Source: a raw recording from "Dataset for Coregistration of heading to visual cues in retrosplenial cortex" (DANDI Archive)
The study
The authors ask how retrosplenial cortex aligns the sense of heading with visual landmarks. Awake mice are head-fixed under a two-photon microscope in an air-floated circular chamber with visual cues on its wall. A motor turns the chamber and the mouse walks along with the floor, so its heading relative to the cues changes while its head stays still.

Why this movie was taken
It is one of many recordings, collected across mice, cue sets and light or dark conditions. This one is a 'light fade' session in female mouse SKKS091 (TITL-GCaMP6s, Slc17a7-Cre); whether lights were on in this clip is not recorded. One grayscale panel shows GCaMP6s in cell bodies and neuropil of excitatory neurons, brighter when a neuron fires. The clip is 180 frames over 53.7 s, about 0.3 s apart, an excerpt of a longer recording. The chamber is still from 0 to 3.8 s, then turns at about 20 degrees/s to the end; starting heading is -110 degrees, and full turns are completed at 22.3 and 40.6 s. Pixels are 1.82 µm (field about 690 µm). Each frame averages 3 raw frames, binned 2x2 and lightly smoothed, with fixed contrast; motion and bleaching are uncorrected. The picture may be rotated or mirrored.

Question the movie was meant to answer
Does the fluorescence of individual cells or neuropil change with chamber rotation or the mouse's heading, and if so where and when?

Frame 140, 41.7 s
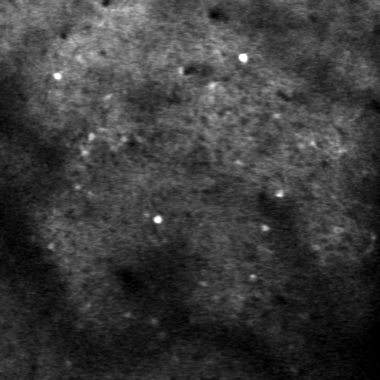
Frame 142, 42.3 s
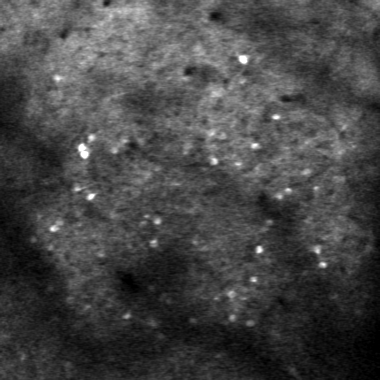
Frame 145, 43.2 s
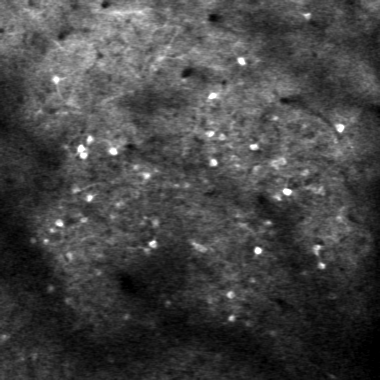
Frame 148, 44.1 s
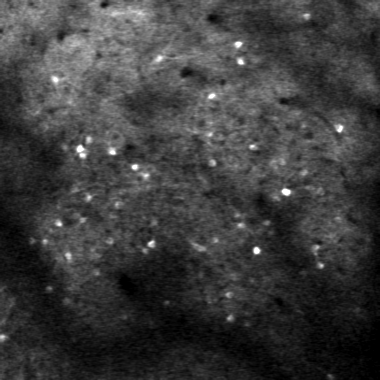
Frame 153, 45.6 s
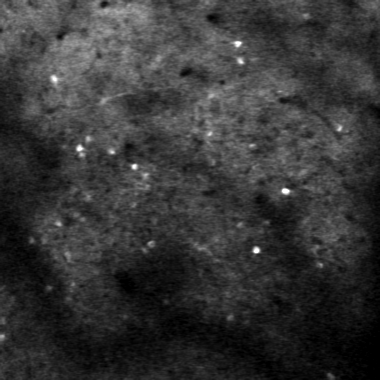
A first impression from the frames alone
A field-wide recruitment of mostly silent neurons begins about one second after the second full turn. Seen: between 41.4 and 43.2 s the bright somata rise from about 20 to nearly 90. The neuropil brightens everywhere, thin processes become visible, and all of this subsides by about 45.6 s. Many of these cells were dark at the same heading on the previous turn. Cells such as the one beside the far-side pair and the upper mid-field cell grow over several frames, which suits staggered spike bursts. Inference: arousal or movement could drive this. Because this is a 'light fade' session with unrecorded lighting, a change in light near the end of the second turn is a third candidate that the notes do not raise. The tissue shifts in the same step, so part of the apparent recruitment may be a change of depth.

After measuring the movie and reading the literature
Body jolt coincides with burst of silent neurons
While a head-fixed mouse walked in a turning chamber, its brain tissue jolted sideways and, over the next few seconds, about 60 bright spots that had been dim or silent for 40 seconds lit up in a staggered burst and mostly faded; sudden movement or alertness is the likely cause, but behaviour was not available to test it.

What caused this event cannot be tested here: pupil, running, video and lighting logs are missing, and there is no z-stack. What can be shown is the event and its likely reality.

For 41 s this patch of retrosplenial cortex was sparsely active. At 41.4-41.7 s the tissue lurched sideways and a much larger set of spots lit up, from 17 to 109 by 43.2 s. Of 91 event peaks, 63 had never reached half their event brightness before, and 98% of those were nearly dark at the same heading one turn earlier. The first reader's observation is confirmed, except that a tail lasts to about 51 s and about a third of the sites had been active before.

The main worry was depth: moving tissue can bring bright cells into view. Dark nuclei and vessels serve as landmarks that do not depend on firing. At the peak 94-96% were still there, against 97-99.7% in quiet stretches and 60% in an apparently different plane of the same region. Cells peaked one after another over about 4 s. Frames with the same sideways offset before the event showed almost none of this signal (0.06 against 0.35). The slightly lower retention means that a small depth shift may have affected some cells.

Similar bursts occur in 2 of 5 other movies, at unrelated headings and turn phases, with landmarks equally preserved. A light change is unlikely, since the paper switched lights in rest periods and one burst is from a cue-swap session, but the fade protocol is not described.

Movement or arousal is the best explanation (inferred). It has limits: only 2 of 9 sharp jolts were followed by a burst, though these were the largest in their clips, and the third burst had no sharp jolt. Motion is thus neither sufficient nor, as a sharp jolt, necessary; a shared change of state would fit better. A spontaneous burst that precedes movement is not excluded at 0.3 s per frame.

The nearest known result is PMC7438634: retrosplenial neurons follow running more than visual cortex does. Populations across cortex also lock to walking bouts with or without depth correction (PMC11136495). Epileptiform flashes in GCaMP6 mice are briefer and repetitive (PMC5604087). What is left is a rare burst of mostly silent cells during forced rotation, not discussed in the source passages read. Averaging three raw frames can blur the order of onsets but not create the burst.

One lead remains. The half-turn pattern, chosen on early frames, matched at 0.41-0.73 before the burst and 0.12 during it. It is one event, possibly affected by bright neighbours, and the heading decoder also fails in quiet periods, so I claim no reset of the heading code.

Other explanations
1. Change of depth brings always-bright cells into focus: about 6% as main cause; a few um may contribute for some cells. For: slightly lower landmark retention and correlation, persistent sideways offset, recruited sites slightly brighter than random at baseline (could be out-of-focus blur). Against: most landmarks retained in all three bursts, staggered peaks, offset-matched frames before the event dark.
2. Change in room light: about 8%. For: light-fade label, lighting unrecorded, fade protocol not described. Against: Methods say lights were switched in rest periods, and this is 37 s into a rotation; a blocker shields the detectors; a burst also occurs in a cue-swap session. A visual response to light cannot be tested here.
3. Heading or turn completion: under 3%. The same cells were dark one turn earlier; the three onsets fall at about -79, -10 and 30 deg and about 1, 3 and 12 s after the second turn.
4. GCaMP-line epileptiform event: about 3%. PMC5604087 describes brief, stereotyped, repeated flashes (about 0.1-0.5 Hz), mainly in Emx1-Cre;Ai93.
5. Spontaneous network burst with movement as a consequence or coincidence: about 10%. One onset per clip at 0.3 s cannot order the two.
6. Display or processing: under 1%. Contrast is fixed, the change is cell-specific. Averaging 3 raw frames and 2x2 binning can blur frames 139-141 and hide the order of onsets, but cannot create a burst that lasts over 10 displayed frames; excerpting hides how often such bursts occur and truncates the one in rec_16005559.

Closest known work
Nearest: PMC7438634 (opened in passages). Two-photon imaging of retrosplenial CaMKII neurons: 25.9% positively and 17.1% negatively correlated with run speed in darkness, more than in V1. Same area, movement-linked activity. What is left as new: a rare burst of mostly silent cells around a tissue jolt during forced rotation, rather than continuous speed correlation.
PMC11136495 (opened in passages): pan-cortical two-photon imaging; large populations follow spontaneous movement/arousal, about 30% of displayed neurons locked to major walking bouts, similar with and without z-motion correction. Same kind of event and same depth worry; differs in area sampled and task.
PMC10238096 (one passage): cholinergic/noradrenergic axons, including putative retrosplenial, track arousal and movement; a candidate mechanism only.
PMC5604087 (opened in passages): epileptiform events in GCaMP6 mice; differs in kinetics and rate.
PMC7318612 (abstract only): z-motion artefacts in behaving mice.
PMC8823706 (abstract only): angular head velocity coding in retrosplenial cortex.

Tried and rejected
Movement alone as trigger: came out against. 2 of 9 sharp jolts were followed by a burst, and 1 of 3 bursts had no sharp jolt.
Dark-soma test: recruited sites were not dark holes beforehand but slightly brighter than random (0.075 against 0.011). This fits faint somata in or near the plane and does not exclude blur from just outside it.
Single-profile test: the first component takes 74%. A depth change or a common burst would both give much shared variance; not decisive.
Similarity to the rec_16005564 plane did not rise (0.38-0.39 in the burst against 0.39-0.41); the opposite direction is untested.
First half-turn test chose sites using frames up to 138, which inflated its pre-event value of 0.80; replaced by the held-out version.
Heading decoding: too unreliable outside the event to support a reset of the heading code.
Heading- or turn-locking of the burst: rejected on timing.

